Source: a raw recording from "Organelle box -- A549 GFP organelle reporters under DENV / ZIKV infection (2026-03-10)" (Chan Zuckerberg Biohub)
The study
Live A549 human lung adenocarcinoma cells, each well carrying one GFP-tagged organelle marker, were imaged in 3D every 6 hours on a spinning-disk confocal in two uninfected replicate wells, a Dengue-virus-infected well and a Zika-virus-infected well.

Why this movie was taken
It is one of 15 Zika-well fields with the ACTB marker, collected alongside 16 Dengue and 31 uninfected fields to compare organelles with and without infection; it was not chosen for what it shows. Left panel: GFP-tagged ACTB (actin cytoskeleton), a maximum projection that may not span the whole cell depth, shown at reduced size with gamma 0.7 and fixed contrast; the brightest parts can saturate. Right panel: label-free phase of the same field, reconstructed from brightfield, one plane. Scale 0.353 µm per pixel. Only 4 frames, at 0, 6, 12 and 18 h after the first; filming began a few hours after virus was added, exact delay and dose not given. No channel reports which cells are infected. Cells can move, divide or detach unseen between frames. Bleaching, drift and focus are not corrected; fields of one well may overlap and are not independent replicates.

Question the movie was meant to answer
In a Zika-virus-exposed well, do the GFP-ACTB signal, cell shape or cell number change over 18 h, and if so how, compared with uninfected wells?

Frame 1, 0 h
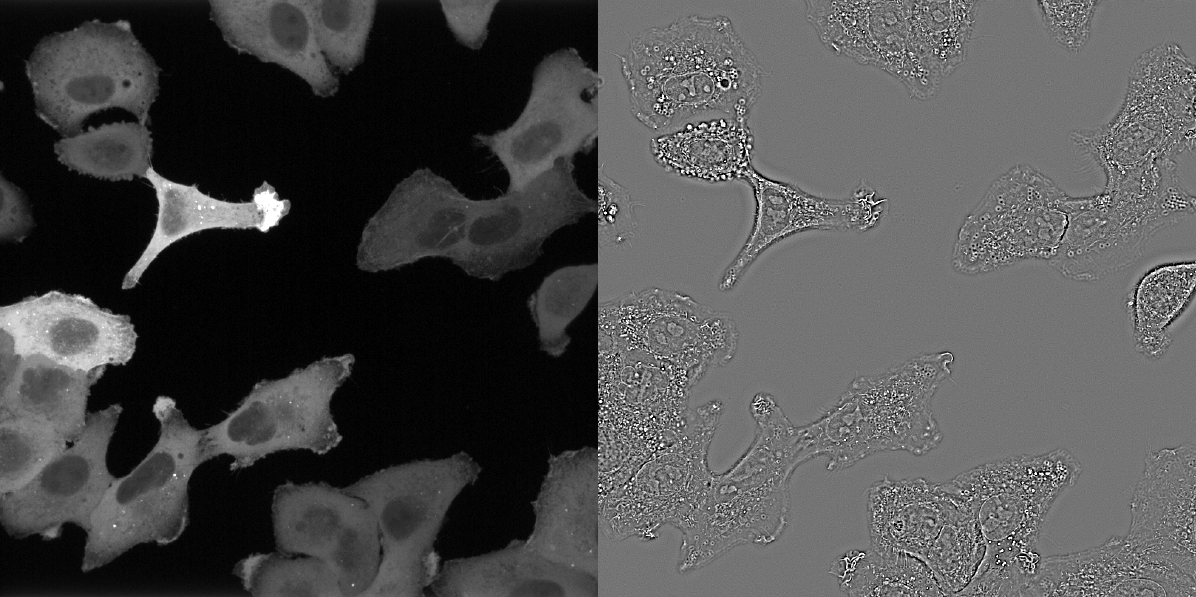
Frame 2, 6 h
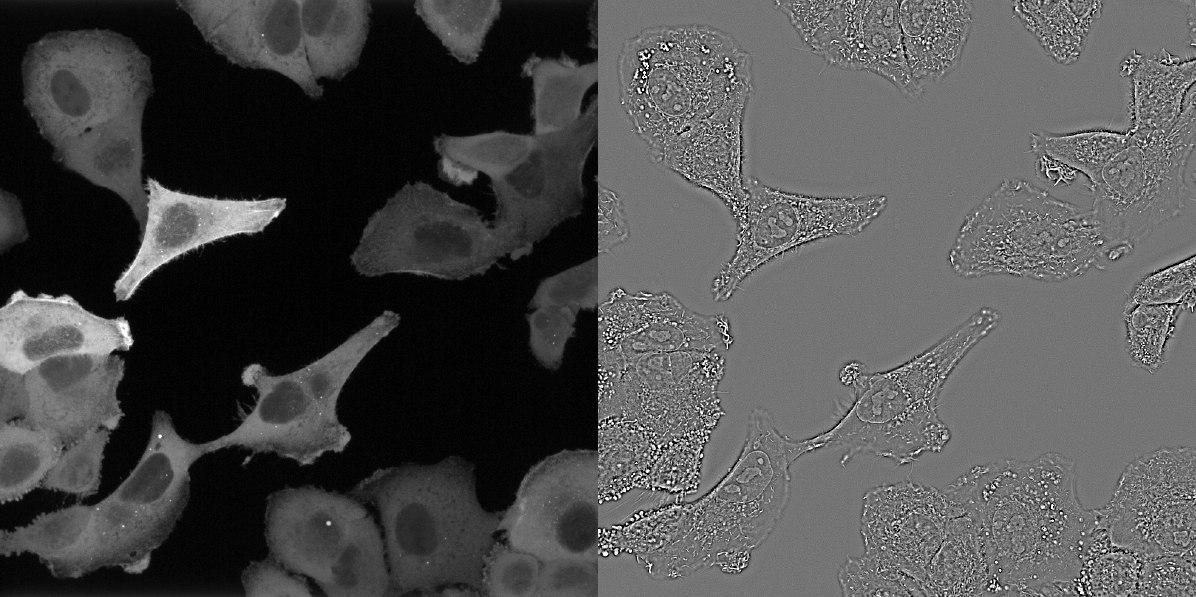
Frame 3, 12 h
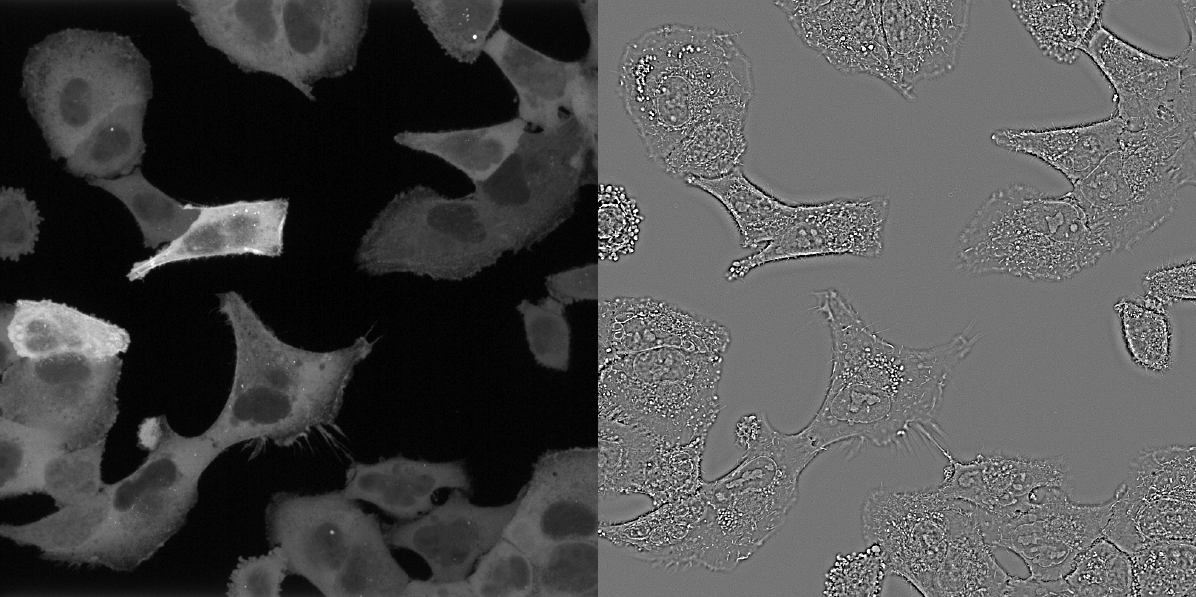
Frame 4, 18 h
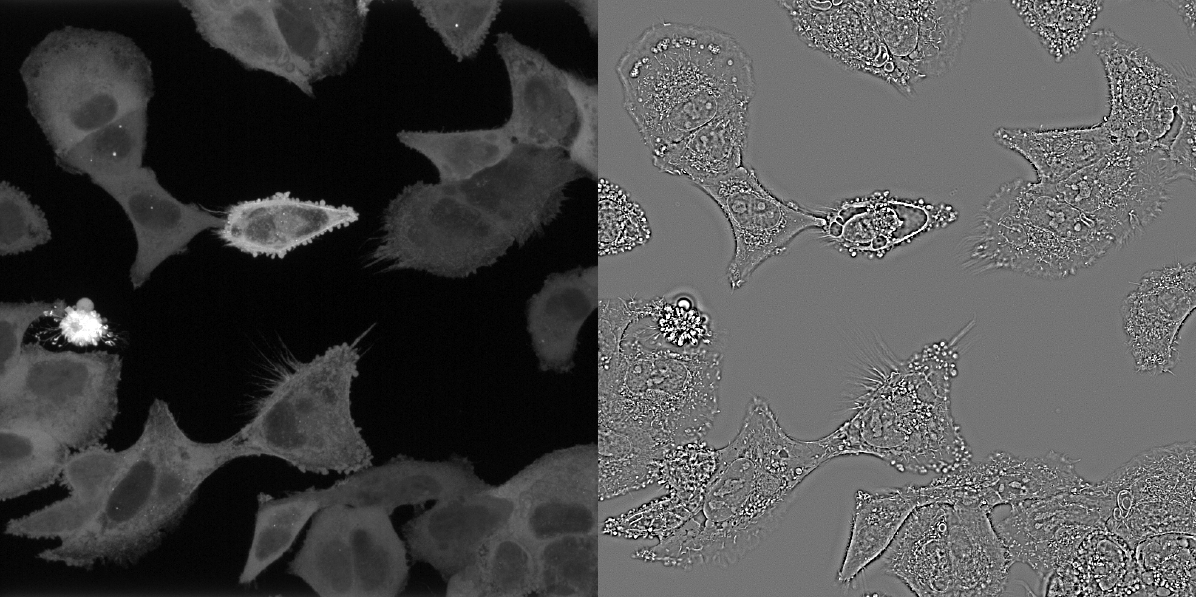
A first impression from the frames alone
Large vacuoles precede collapse in one cell and appear in a second contracting cell, as if two stages of one death route. The island cell retracted and gained smooth ring-walled compartments at 12 h. A small, knobbly, saturated body lay in its place at 18 h. The former three-armed cell reached a vacuolated, contracted, blebbing state only at 18 h, so the cells look asynchronous on a shared path. Zika is known from other work to cause ER-derived vacuoles and paraptosis-like death. The staging is inference from two cells, and no channel shows which cells are infected.

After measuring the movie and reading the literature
Zika-well cells form large vacuoles; death link unproven
In a Zika-virus-exposed well, one cell had shrunk slightly and held giant clear compartments by 18 hours, but the neighbour thought to show the same thing before collapsing had only small rings that were not visibly empty, and two cells in other fields seem to have collapsed without vacuoles seen beforehand, so two stages of one death route are not shown.

First, what could not be tested: infection, vacuole origin and mode of death have no marker, frames are 6 h apart, and cells were linked by position and brightness.

Two bright GFP-actin cells were said to be at successive stages of one death route. The island cell does retract by 12 h, shows ring-walled profiles in phase, and gives way to a knobbly saturated body at 18 h. The three-armed cell shows no large vacuole through 12 h and at 18 h is a blebbed spindle with a giant lumen and smaller ones; it is only about 10% smaller than at 12 h. The description is largely right.

The link is weaker. The spindle's big lumen is GFP-poor (0.13-0.17 against 0.47-0.56 in cortex), whereas GFP is not lower inside any of 3 island rings. But the spindle's nucleus is nearly as dark (0.189), one of its small vacuoles barely differs from its surroundings, and a projection compared with a single plane could hide empty rings. So equivalence is unproven, not disproved.

Other movies support vacuolation but not the sequence. ZIKV_12 has several cells with large lumens by phase; ZIKV_10 has none that last; DENV_10 has 2 cells with packed vacuoles at 18 h; 0 of 2 uninfected movies show them by eye. Of 3 collapses with an inspectable previous frame, 1 had rings and 0 had a giant lumen. The one giant-vacuole cell that could be followed did not collapse in 6 h. Short stages could be missed. An automated score leaned the same way at 18 h but overlapped with uninfected fields, and blebbed cells occur in uninfected fields too.

I favour late cytopathic change in a flavivirus-exposed well without a demonstrated vacuole-to-collapse step (about 55%). Virus as cause is inferred: one well per virus, infection unmarked, scoring not blind. Cell-in-cell structures, macropinocytic vacuoles and apoptosis remain open.

The record reports none of this and no dataset paper was found. The general idea is established: the nearest source I opened, a review, describes time-lapse and EM of ER-derived vacuoles ending in paraptosis-like death; infected myoblasts vacuolate without caspase activation. The primary paper could not be opened. Faster imaging with ER, infection and death markers would test the order.

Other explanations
Not mutually exclusive; probabilities are judgements.
1. One vacuolation-to-collapse, paraptosis-like route for these two cells (about 15%). For: rings precede collapse in 1 cell; Zika-induced ER vacuolization and paraptosis-like death are published. Against: 0 of 3 collapses had a giant lumen beforehand, the followed giant-vacuole cell did not collapse, no marker.
2. Island rings are actin-rich folds, blebs or macropinosome-like profiles rather than vacuoles (about 50%, those rings only). For: GFP not lower inside 3 of 3. Against: projection against one plane could produce this.
3. Cell-in-cell for the ZIKV_12 crescent cell (about 25%; spindle about 10%). For: rounded body inside a crescent lumen. Against: no separate cell seen entering; a vacuole bending around one nucleus of a binucleate cell also fits.
4. Macropinocytic or osmotic vacuoles, or GFP-actin overexpression or light stress (about 15%). For: both focal cells are the brightest in the field. Against: ZIKV_12 crescent and spindle cells are dim; 0 of 2 uninfected movies show them.
5. Ordinary apoptosis producing the collapsed body: fits the knobbly shape; untestable without a caspase reporter.

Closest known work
Nearest that I opened: PMC6971992 (review, passages): time-lapse and EM showed extensive ER-derived vacuoles ending in paraptosis-like death in Zika-infected cells, vacuolization unaffected by ZVAD. Same: the claimed sequence. Differs: infection and origin shown there; no A549 GFP-actin series in the passages read. Left as new: at most that giant lumens and collapse were not seen in sequence in the few cells here.
PMC7508361 (opened, passages): Zika in primary human myoblasts, strong vacuolization, no significant caspase-3/7 change, no TUNEL. Same: vacuolated cells. Differs: myoblasts, EM at 48 h, infection verified.
PMC11542918 (opened, passages): protective giant single vacuole by a macropinocytosis-like process in detached epithelial cells with disrupted actin. Same: giant lumen. Differs: suspension, drug, no virus.
PMC5470047 (Monel 2017, the primary paper behind the review): tried, not in the collection.
Abstracts only: PMC9555206 and PMC7697661, vacuoles in Zika-infected neural progenitors; PMC9431523, Zika cytopathic kinetics in A549 by impedance.

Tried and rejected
Automated vacuole score. Ridge length at 18 h: 94, 112, 54 px in ZIKV_11, 12, 10; 172 in DENV_10; 0 and 0 uninfected. Dark area at 18 h: 1044, 2024, 695; 1689; 458 and 800. It responds in the visible cases, but ridge hits also occur at 0 h in ZIKV_12 (74) and uninfected1_9 (61), at 6 h in ZIKV_10 (118, with dark inclusions), and in uninfected fields later (27 and 30); ZIKV_10 dark area is below an uninfected field. Supportive only. Island area over time rejected (merged masks). DENV_10 collapsed body not counted, its earlier identity being unclear. ZIKV_12 bodies at 12 h not counted: possible forerunners at 6 h are already rounded. Left-edge blebbed cell is cropped and was not scored. Four listed movies not opened (limit of five).

